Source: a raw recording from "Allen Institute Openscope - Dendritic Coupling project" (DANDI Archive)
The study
Awake, head-fixed mice, free to run on a wheel, view Gabor sequences or natural movies that later sessions violate. It asks whether coupling between apical dendrites and cell bodies depends on how well visual input matches predictions.

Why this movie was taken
It is one of many such recordings, not chosen for its content, from a session including reversed movies. Female mouse 698808 (Rbp4-Cre;Camk2a-tTA;Ai93, 118 days), anteromedial visual area. Layer 5 pyramidal neurons express GCaMP6f (brighter when calcium rises). Two planes imaged together: left, nominal 8 µm, aimed at apical dendrites; right, nominal 320 µm, aimed at cell bodies. Bright cells can ghost at the same spot in the other panel. Contrast is fixed but separate per panel (gamma 0.7). Motion-corrected and denoised by the authors; 3 raw frames (9.5 Hz) averaged per frame, about 0.32 s; 160 frames, 0 to 50.12 s. Scale not recorded. Movies, with 1 s blanks between: 'Touch of Evil' forward 0.7-9.7 s; 'flower' forward then reversed 10.7-19.7; 'Touch of Evil' reversed 20.7-29.7; 'flower' forward 30.7-39.7; 'worms' reversed 40.7-49.7. Mean running (2.5 s bins): 0 cm/s to 22.5 s, 1-2 to 27.5, 17-27 to 35, 0-2 to 47.5, then 20.

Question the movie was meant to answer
Does calcium change in either plane, where and when, and is any change related between planes or to the movies or running?

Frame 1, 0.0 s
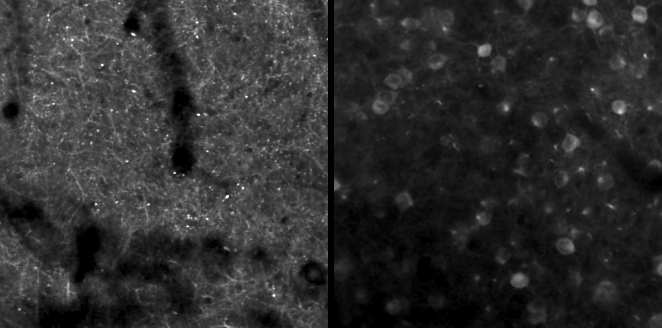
Layer 5 pyramidal neurons span the cortex. Their cell bodies collect input through basal dendrites and fire the output spikes, while a long apical trunk climbs to layer 1 and branches into a tuft, where feedback from other areas arrives. In other work, spikes travel back up the trunk and strong tuft input can trigger dendritic calcium spikes that promote burst firing. The experiment asks whether this two-way coupling shifts when visual input departs from what the mouse expects. GCaMP6f reports calcium at both ends, which follows spiking only indirectly and decays over hundreds of milliseconds.

At this moment the mouse is still and the first movie has not begun, so this is a single pre-stimulus view. In the superficial plane, a dense mesh of fine processes with bright puncta fits tuft branches, some cut end-on, though axons may contribute; blood vessels leave dark gaps. In the deep plane, scattered somata mostly show a bright cytoplasmic rim around a dimmer nucleus, where the sensor is largely excluded, and small bright spots between them are probably dendrites in cross-section. A few somata are much brighter, but one frame cannot separate recent firing from high sensor expression, nor match any tuft branch to its soma.

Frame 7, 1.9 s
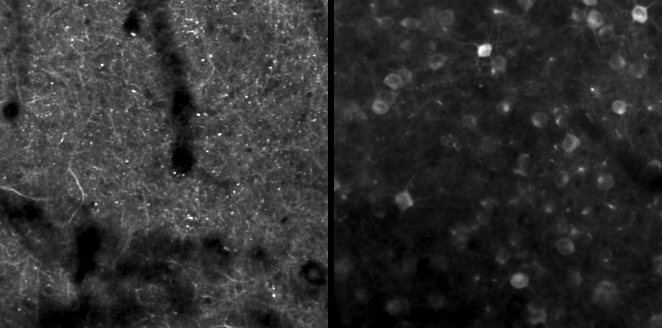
A small subset of layer 5 neurons raises its calcium while most neighbours barely change, as expected if only a few cells fire at once. The increase follows the start of 'Touch of Evil' at 0.7 s: an already bright soma, one near the edge of the field and a diamond-shaped soma brighten mainly by 1.6 s, with fine processes beside some of them becoming clearer. Probably each fired a short burst. A few other somata dim, consistent with calcium from earlier firing being cleared.

In the superficial plane, one long branch near a vessel flashes at 1.6 s, with a few short processes by the upper vessel, and is already fading at 1.9 s. A second, curved branch and short stretches near it are still rising then, while the mesh around them stays mostly steady. Back-propagating spikes or local dendritic spikes could fill such stretches, though axons remain possible. The curved branch lies near the diamond-shaped soma's position in the other plane, but its thin, extended form does not fit a simple ghost, and it rises after that soma has levelled off.

The two planes are coactive, yet nothing shows shared cells. The mouse is still, so running is not the cause; a visual response is plausible, but this is one trial.

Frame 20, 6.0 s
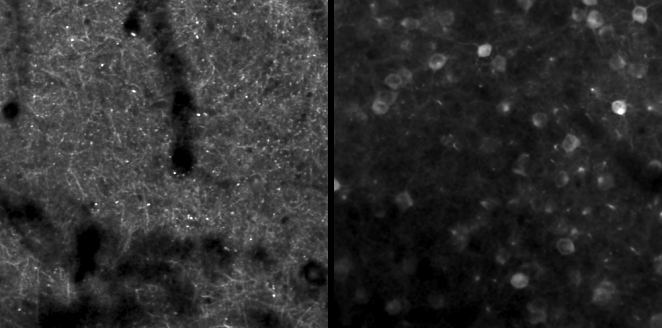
A multi-branch dendritic event opens this interval, then layer 5 activity passes through a series of different cells. At 2.2 s the curved branch, short stretches beside it and branches around a small vessel at the field edge peak together, and they are dark by 2.8 s. A blurred, soma-sized glow appears among them in the deep plane over 2.2-2.8 s. It does not copy the branches, so ghosting fits poorly; one arbor with an out-of-focus parent soma is plausible but unproven.

The diamond-shaped soma and the already bright one dim as calcium is cleared. A soma with an intense spot at one side flares at 4.1 s, while a cell at the field edge peaks at 4.1-4.4 s, its long dendrites filling with calcium. A soma near the far edge, only moderate through 4.4 s, is strongly bright at 4.7 s and still raised at 6.0 s. GCaMP6f usually decays within a second or so after a brief burst, so that cell probably kept firing.

At 3.2-3.5 s a branch beside the lower vessels and a group in the corner of the tuft plane also flash, with only a dim, blurred somatic rise near the first. Parent somata may lie outside the imaged planes. With the mouse still, film content or ongoing activity could drive these turns.

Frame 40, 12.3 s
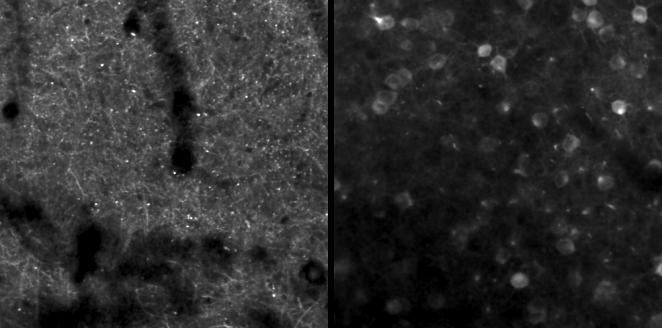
Layer 5 activity keeps rotating through a few cells, with most of the population quiet. Late in the first film a soma near the field's corner flares at 7.6 s, and the corner soma beside it becomes intensely bright at 8.2-8.8 s, its dendrites standing out, before fading through 11.3 s. The second probably fired a strong burst or several, followed by calcium clearance. Another soma rises weakly at 9.1-9.5 s. The blank brings no obvious shared response. About 1 s into 'flower', the far-edge soma that had fired at 4.7 s bursts again. By 12.3 s three more somata have brightened: one touching a steadily bright neighbour, one at the field edge, and one with an intense spot at its side, perhaps a proximal dendrite.

In the superficial plane, a thick oblique process stays lit for about a second, from 6.6 to 7.6 s. A straight segment near the opposite corner flashes at 9.5-9.8 s, with the weak somatic rise but far from it laterally, and a short curved process lights up at 11.7 s. A narrow, perfectly straight streak beside the lower vessels at 8.2 s may be an imaging artefact, so it is weak evidence for a dendrite. The mouse remains still, so running cannot explain the turnover; film content or ongoing activity could.

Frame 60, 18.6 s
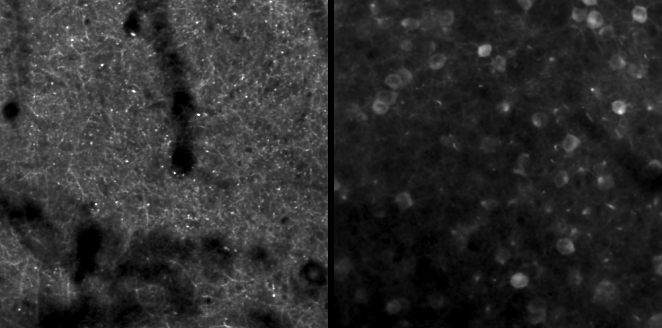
Layer 5 neurons keep taking turns in brief bursts, and by 18.6 s most are back near their resting calcium. At 12.6 s another soma flares, with a smaller second rise at 13.9-14.2 s. The edge cell and the one with the intense spot have faded by 13.2 s, and the third soma active at 12.3 s clears by 14.5 s. At 14.5 s a previously dim soma flares together with a small spot beside it, perhaps its dendrite in cross-section, and both are nearly gone by 15.4 s. The strongest burst is a soma near the top edge, which peaks at 14.8 s and fades over about a second.

In the tuft plane, the thick oblique process and the straight corner segment that lit earlier flash again around 14.2 s. Several branches by the field edge light up together at 16.7 s, and a kinked process, in pieces, at 17.7 s. A soma close to the kinked process laterally peaks one view later, at 18.0 s, as the process is already fading. A steep apical trunk could link them, but a single coincidence cannot establish this.

The switch to reversed 'flower' within this interval brings no obvious population-wide response, and the mouse is still.

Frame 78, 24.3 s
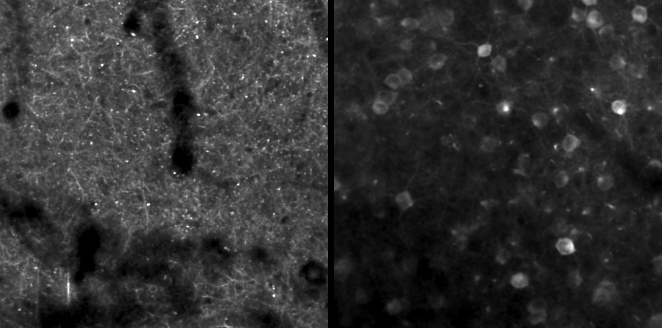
Layer 5 neurons are mostly quiet through the blank and the start of reversed 'Touch of Evil', then several raise calcium over about a second and are bright together at 24.3 s. Two well-separated somata climb step by step from about 23.3 s, one of them from an already raised level near the far edge, and a compact cell with an intense spot joins abruptly at 24.3 s. Small nearby spots, probably dendrites in cross-section, rise too. The staged climb fits accumulating spikes better than one synchronous burst. Most neighbouring somata stay near baseline, so this is a shared event within a small subset.

The rise begins more than 2 s into the film, so it is not a prompt onset response. It also falls in the first bin with slow running, so film content, arousal or movement could each contribute.

Superficially, a cluster of puncta brightens at 20.5-21.4 s and a short oblique process flashes at 22.4 s, without an obvious somatic partner. At 24.0-24.3 s a vertical streak appears by the lower vessels. It sits in exactly the place of the streak at 8.2 s, when a different soma was active, so it is probably an artefact and no evidence for dendrite-soma coupling.

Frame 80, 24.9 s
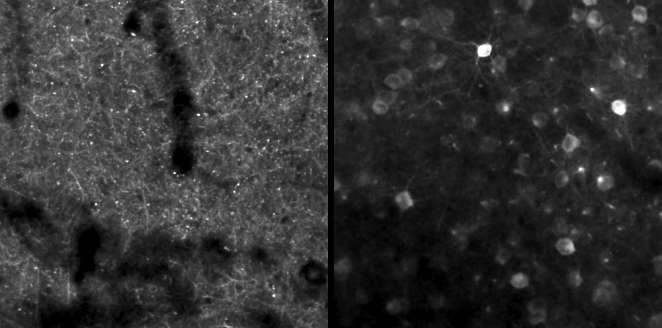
Layer 5 neurons extend the shared rise at 24.3 s into staggered bursts. The soma near the far edge jumps to its peak at 24.6 s, with descending processes visible, and is only slightly dimmer at 24.9 s. The upper soma, the one already bright at the start, has barely risen at 24.6 s, then flares at 24.9 s as calcium makes its radiating basal dendrites stand out, so its strong burst starts later than the others. The diamond-shaped soma brightens at 24.6 s. Another soma gains an intense spot at its side by 24.6 s, followed by a spot beside it, while two cells active at 24.3 s begin to dim.

In the tuft plane, fine branches light up at 24.6 s, mostly above and around the far-edge soma's lateral position, and have largely faded by 24.9 s. Tuft and soma may be active together here, but several other somata rise in the same view, and the far-edge soma's earlier bursts brought no such branches. A bright spot directly over that soma could be ghosting, but the spread-out branches fit that less well. The upper soma's flare has no clear superficial partner. Film content and slow running remain inseparable.

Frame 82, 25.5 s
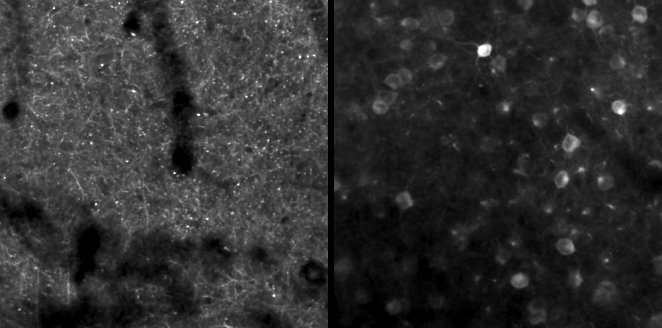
The layer 5 cells that burst together are now mostly clearing calcium, while one neighbour begins its own rise. The far-edge soma falls steadily from its peak, exposing its cytoplasmic rim and a brighter patch at one side by 25.5 s. The soma with the intense side spot fades over the same period. In the upper neuron, the basal dendrites dim while the soma still looks intense. Thin processes usually clear calcium faster because of their high surface-to-volume ratio, but the soma is near the display limit, so its own decline may be partly hidden.

A previously modest, oval soma between these cells brightens abruptly at 25.5 s, strongest on one side, probably from a fresh burst. The small bright spot beside it fades as the soma rises, so it probably belongs to another cell.

In the tuft plane, the long branch by the vessel that flashed at 1.6 s lights up again, weakly, at 25.2 s. The diamond-shaped soma, which also fired at 1.6 s, peaked shortly before at 24.6-24.9 s, so the two may be related, though the timing is loose. The oval soma's rise has no visible superficial partner. Slow running and the reversed film continue, leaving the cause unresolved.

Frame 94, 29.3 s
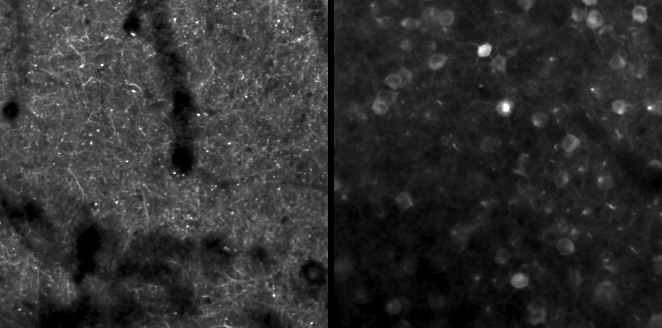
One or a few layer 5 tufts fire the broadest dendritic event so far. At 27.4 s several connected branches in the corner of the superficial plane light up together, with more along the adjacent edge, and all are dark again by 28.1 s. Some of the same corner branches had flashed together at 3.2 s, which fits a recurring arbor. Such widespread, brief calcium fits a dendritic spike or back-propagating burst filling much of a tuft. A soma peaks in the same view and fades just as fast, but lies far away laterally; the tuft's parent may be outside the field.

Other neurons fire in turn. The oval soma that rose at 25.5 s peaks by 26.2 s and clears by 26.8 s. The upper neuron dips by 26.2 s, climbs again to a new peak at 27.7 s and then declines, so it probably fired again rather than simply clearing slowly. At 29.0-29.3 s a compact cell flares while a few tuft branches offset from it brighten in step, a looser candidate for coupling.

The tuft event falls near the change to fast running, but most somata stay quiet afterwards, so running does not simply raise everyone's calcium.

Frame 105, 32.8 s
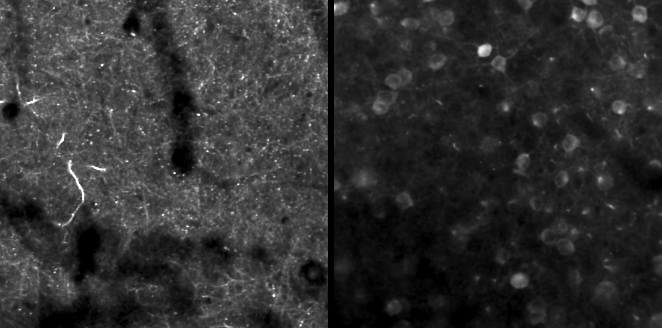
At 32.8 s, one layer 5 neuron probably fills much of its apical tuft with calcium. A long curved dendrite, short stretches beside it and branches around the small vessel at the field edge start to brighten at 32.5 s and are all intensely bright at 32.8 s. The same set lit together at 2.2 s, so its shared timing has now repeated, which fits one arbor weaving through the plane, driven by a dendritic spike or a back-propagating burst.

In the deep plane, a blurred, soma-sized glow appears with it, laterally among these branches, just as it did at 2.2 s. It does not copy their shape or position, so ghosting fits poorly; an out-of-focus parent soma is plausible. The repeat makes this the strongest coupling candidate yet, but a weaker glow at 25.2 s came without these branches and no trunk is visible, so it is unproven.

Earlier, the compact cell fades steeply by 29.9 s, when tuft branches flash along the opposite edge as the blank begins. Two somata, one of them touching the upper neuron, rise in the blank at 30.3 s. The oval soma bursts again at 31.5 s, soon after a separate short process. The start of 'flower' brings only these scattered rises despite fast running.

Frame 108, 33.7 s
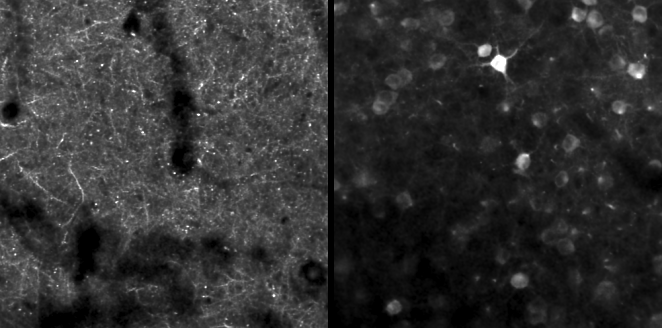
The same layer 5 tuft branches fire twice within about 0.6 s. The curved dendrite and its nearby stretches dim together at 33.1 s, brighten together at 33.4 s, then fade by 33.7 s. This shared repeat strengthens the single-arbor reading and suggests two separate calcium events. The soma-sized glow below them dips only slightly at 33.1 s and recovers at 33.4 s, compatible with a slower-clearing parent soma but too shallow to prove it. By 33.7 s different fine branches light up beside the field edge, and others near the upper vessel.

Four somata join in a staggered order. The soma beside the corner cell, last bright at 7.6 s, and a mid-field soma rise at 33.1 s; the first peaks at 33.4 s, while the second dips and rises again. A lower soma follows a similar double rise. The partner touching the upper neuron starts at 33.4 s and reaches the display limit by 33.7 s, its basal dendrites filling with calcium, probably during a sustained burst. The upper neuron itself keeps fading. The upper-vessel branches are a loose candidate partner. Fast running and 'flower' coincide, but most cells stay quiet.

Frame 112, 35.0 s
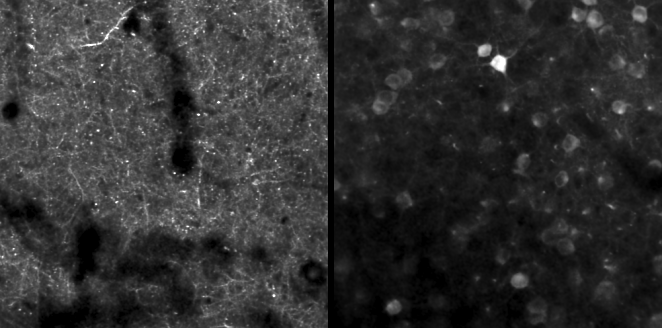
Layer 5 neurons are now mostly clearing calcium from their staggered bursts, each at its own pace. The soma beside the corner cell is nearly back to baseline by 34.4 s, while the mid-field soma declines steadily to 35.0 s. The upper neuron's touching partner stays at the display limit until about 34.7 s. Its faint ghost in the other panel, which is not saturated, keeps rising to 34.4 s and then falls, so the cell probably fired for close to a second before stopping.

In the tuft plane, the curved dendrite keeps fading, and the soma-sized glow beneath it sinks over the same period. Their shared decline modestly supports a common cell. The branches at the field edge stay lit together from 33.7 to 34.4 s and are mostly dark by 34.7 s, when a beaded cluster flashes elsewhere. Their timing resembles the touching partner's, but they lie far from it.

At 35.0 s a long, thick oblique dendrite beside the upper vessel lights up abruptly, with no matching somatic rise. It fires as the touching partner declines, which argues against a simple pairing; a local dendritic spike or an unimaged parent soma could explain it. Fast running and 'flower' continue throughout, so neither alone explains the turnover.

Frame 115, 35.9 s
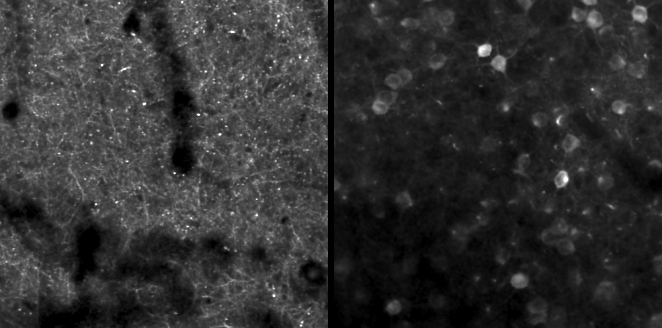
One layer 5 neuron starts a new burst while the touching partner of the upper neuron clears calcium from its long one. The oval soma that fired at 25.5 and 31.5 s brightens at 35.6 s and again at 35.9 s, its cytoplasmic rim strongest on one side around a dimmer nucleus. This stepwise rise probably reflects repeated spikes, and the return of the same cell shows that activity recurs in particular neurons as well as moving between them. The partner soma and its basal dendrites dim steadily, whereas the upper neuron touching it brightens modestly, showing that even adjacent cells follow separate time courses. At 35.9 s a bright, short crescent also lights up abruptly, either a dendrite or the rim of a soma cut at its edge; it is well separated from the oval soma, so it probably belongs to another cell.

In the tuft plane, the thick oblique dendrite is mostly dark by 35.3 s, so its calcium event was brief. By 35.9 s only short, scattered stretches have brightened, none clearly matching the oval soma.

Running falls to near zero in the bin beginning at 35 s while 'flower' continues. These few changes give no sign of a population-wide response to slowing.

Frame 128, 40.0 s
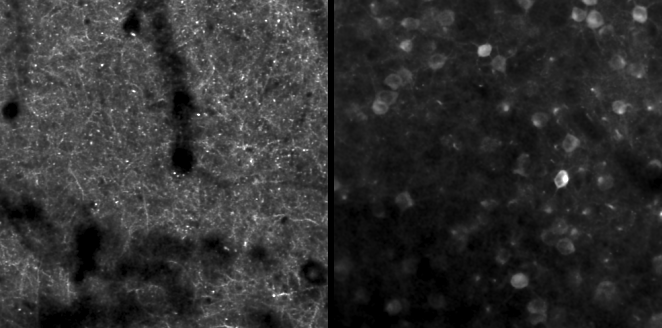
The oval layer 5 neuron stops briefly, then probably fires for seconds, and a tuft process now becomes active with it. Its calcium drops at 36.6 s, climbs again by 37.2 s and stays high from 37.8 s to 40.0 s, too long for one short GCaMP6f transient, so repeated spikes probably keep refilling it. A long process running out to the field edge in the tuft plane, dark before, lights at 38.1-38.5 s, nearly fades, then returns from 39.4 s. It lies to one side of the soma and has a different shape, so ghosting fits poorly. It did not light during the oval cell's earlier, shorter bursts, so this is a coupling candidate that may need sustained firing.

The touching partner of the upper neuron has nearly reached baseline by 37.2 s, and the upper neuron bursts again near 38 s. A soma in the pair near the opposite edge flares at 36.2-36.6 s and decays over about a second, as after a single burst. The crescent fades by 36.6 s.

At 39.7-40.0 s several separate tuft branches brighten on the same side as the process, a small deep-plane spot lights at the field edge, and a compact upper soma rises far away. The mouse is nearly still and 'flower' ended at 39.7 s. An offset response is possible, but similar flashes occurred mid-film.

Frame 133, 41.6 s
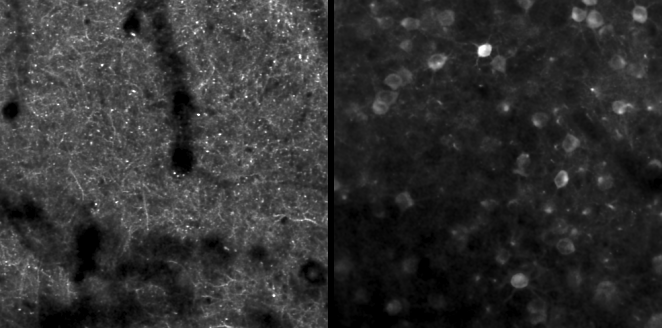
The oval layer 5 neuron winds down its long activity as others fire in sequence. Its calcium stays high through 40.3 s, then falls steadily to 41.6 s without refilling, so its firing has probably slowed sharply. The long tuft process that joined it at 38.1 s stays lit through this interval, fluctuating and brightening again at 41.6 s, so the two do not fall in step. Either the process belongs to another cell or the dendrite has activity of its own. The compact upper soma and most other tuft branches lit at 40.0 s dim by 40.3 s, fitting brief events; the deep edge spot follows by 40.7 s.

A mid-field soma rises modestly at 40.7 s, strongest on one side, then fades. A soma some distance to one side of the upper neuron flares abruptly at 41.3 s, its rim and short neurites filling with calcium, and is already clearing by 41.6 s, probably after a short burst. The upper neuron itself jumps at 41.6 s, its basal dendrites clearer, suggesting renewed spiking. A short process at the lower field edge also lights by then, far laterally from it, so neither flare has an evident tuft partner.

Reversed 'worms' began at 40.7 s with the mouse nearly still; these staggered rises could include onset responses, but most neurons stay quiet.

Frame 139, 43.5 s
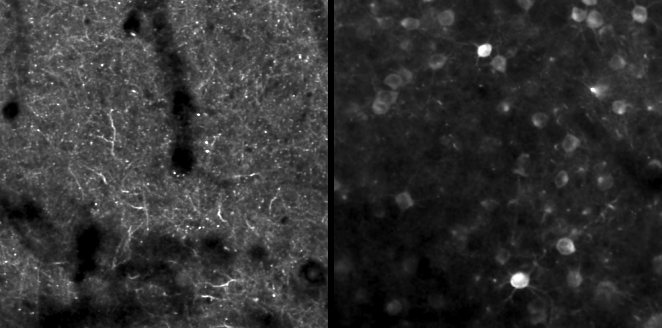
Layer 5 dendrites and somata abruptly become active together at 43.5 s, after a staggered sequence of bursts. Many separate tuft branches light up across the lower half of the superficial plane, where only a kinked process and a few small spots had brightened at 43.2 s. A lower soma, silent all recording, creeps up from about 42.6 s and jumps toward the display limit at 43.5 s, its basal dendrites filling with calcium. The soma above it and, more weakly, the one beside it also rise, and a thin beaded process lights up. Several branches overlap these somata laterally, making this a strong coupling candidate, though one arbor or several tufts could contribute. Unmoved vessels and puncta argue against a tissue shift.

Earlier, the oval soma bursts once more at 41.9-42.2 s and clears by 43.5 s, and the long tuft process peaks with it at 42.2 s, then fades, which renews that candidate pairing. A soma with a bright side patch flares at 42.2-42.6 s and fades slowly, and a beaded tuft cluster flashes directly over it. The upper neuron stays bright, probably still firing. The kinked process also lit at 17.7 s, again just before the soma above peaked or rose.

The mouse is nearly still, 2.8 s into 'worms', so a running or onset response is unlikely; film content remains possible.

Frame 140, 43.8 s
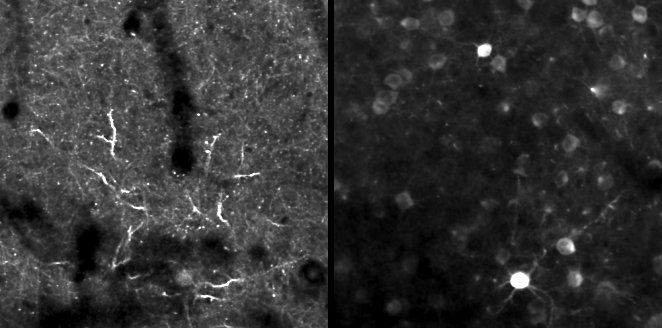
The shared layer 5 event grows in both planes, which strengthens the case for coupling between tuft and soma. In the tuft plane, mostly the same branches that lit at 43.5 s become more than twice as bright at 43.8 s, and a few more join. This parallel build-up fits one wide arbor crossing the plane in pieces, filled by repeated back-propagating spikes, dendritic calcium spikes or both. The kinked process near the edge fades instead, so it probably belongs to another cell.

The lower soma reaches the display limit as calcium fills its radiating dendrites, and the long beaded process grows clearer, as expected from a continuing burst. The small soma beside it and the soma above also brighten, so parentage is not settled. The soma above peaked at 24.3 and 27.4 s without these branches, whereas the lower soma and the branches had both been silent until now, which favours the lower soma. A round glow among the branches matches the lower soma's position and is probably its ghost; the sharp branches do not resemble it. The soma's slow climb began before any branch lit, but frames averaged over 0.32 s cannot show which led the main burst. The mouse remains nearly still during 'worms', and most other somata stay quiet.

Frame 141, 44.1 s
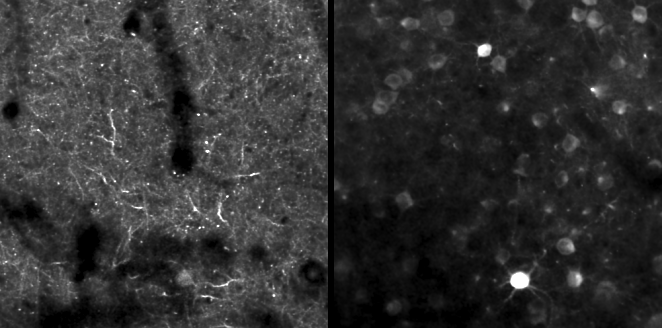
The shared layer 5 event passes its peak in the dendrites, while the lower soma still holds high calcium. Nearly all the tuft branches that built up together at 43.5-43.8 s dim together by 44.1 s, none relighting and no new ones joining. Rising and falling in step across separate stretches supports one arbor, or tufts driven together, with the dendritic calcium spikes or back-propagating burst probably over or weakening. The lower soma's radiating dendrites also dim and the long beaded process largely fades, yet the soma stays at the display limit. Thin branches usually clear calcium faster, so this lag need not mean continued somatic firing, and a somatic decline could be hidden.

The round glow in the tuft plane persists as the branches around it fade, tracking the still-bright soma and supporting the ghost reading. A soma above the lower cell dims too, while the small one beside it stays bright, so parentage remains open. 'Worms' continues with the mouse nearly still.

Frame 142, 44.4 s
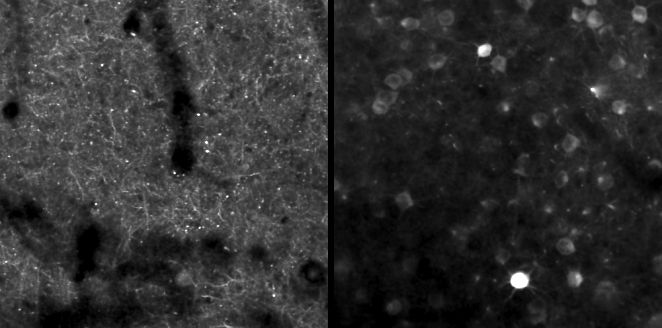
The layer 5 tuft event is ending: calcium is cleared from nearly all the branches together, without a second flash. By 44.4 s, about 0.6 s after their peak, the thick stretches have lost about four-fifths of their signal and sunk almost into the surrounding mesh, leaving faint traces, clearest near the lower soma's lateral position. This shared decay, close to GCaMP6f's own speed, suggests that dendritic spikes or back-propagating bursts have stopped. It again favours one arbor or tufts driven together.

In the deep plane, the lower soma still looks saturated while its radiating dendrites thin and fade. Its presumed ghost among the tuft branches, which is not saturated, drops by nearly half between 44.1 and 44.4 s, so somatic calcium is already falling steeply behind the display limit. The soma follows the tuft down about one view later, as expected if the same burst ended in both and the thicker compartment clears more slowly; some continued firing is possible. The small soma beside it and the one above both dim, and the upper neuron also declines.

'Worms' continues with the mouse nearly still, so neither explains this ending.

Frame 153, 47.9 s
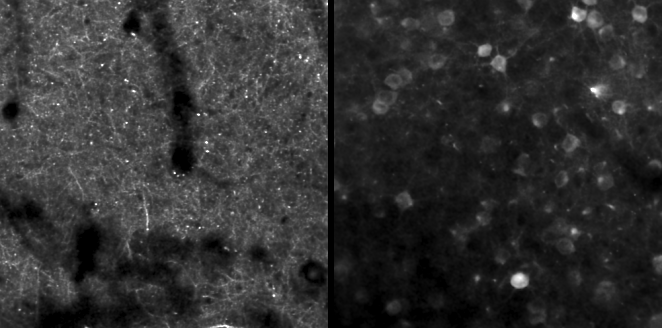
The lower layer 5 soma holds a raised calcium level long after its candidate tuft is dark. Its unsaturated rim and its ghost fall fast until about 45.1 s, then level off at roughly 30% of the peak until 46.3 s, then decline slowly; the soma is still bright at 47.9 s, about 3.5 s after the branches faded. A plateau fits continued, sparser spiking better than slow clearance alone, although heavy calcium loading could contribute. The small soma beside it is nearly dark by 45.7 s, so the two cells decay independently.

The soma with the bright side patch, active since 42.6 s, peaks again at 46.0-46.3 s, and the beaded tuft cluster directly over it flashes at 46.0 s, as it did at 42.6 s. The cluster is branched and fades while the soma stays bright, so simple ghosting does not explain it; this is a repeated coupling candidate. A mid-field soma also peaks at 46.0 s.

At 47.9 s the upper neuron's touching partner and a soma near the top edge rise while the upper neuron keeps dimming. A straight tuft branch near the lower vessels and a process at the lower field edge brighten together, and a dim soma directly below the straight branch rises with them, another possible pair. This last group falls in the first fast-running bin, still during 'worms', so movement or arousal may contribute, but most somata stay quiet.

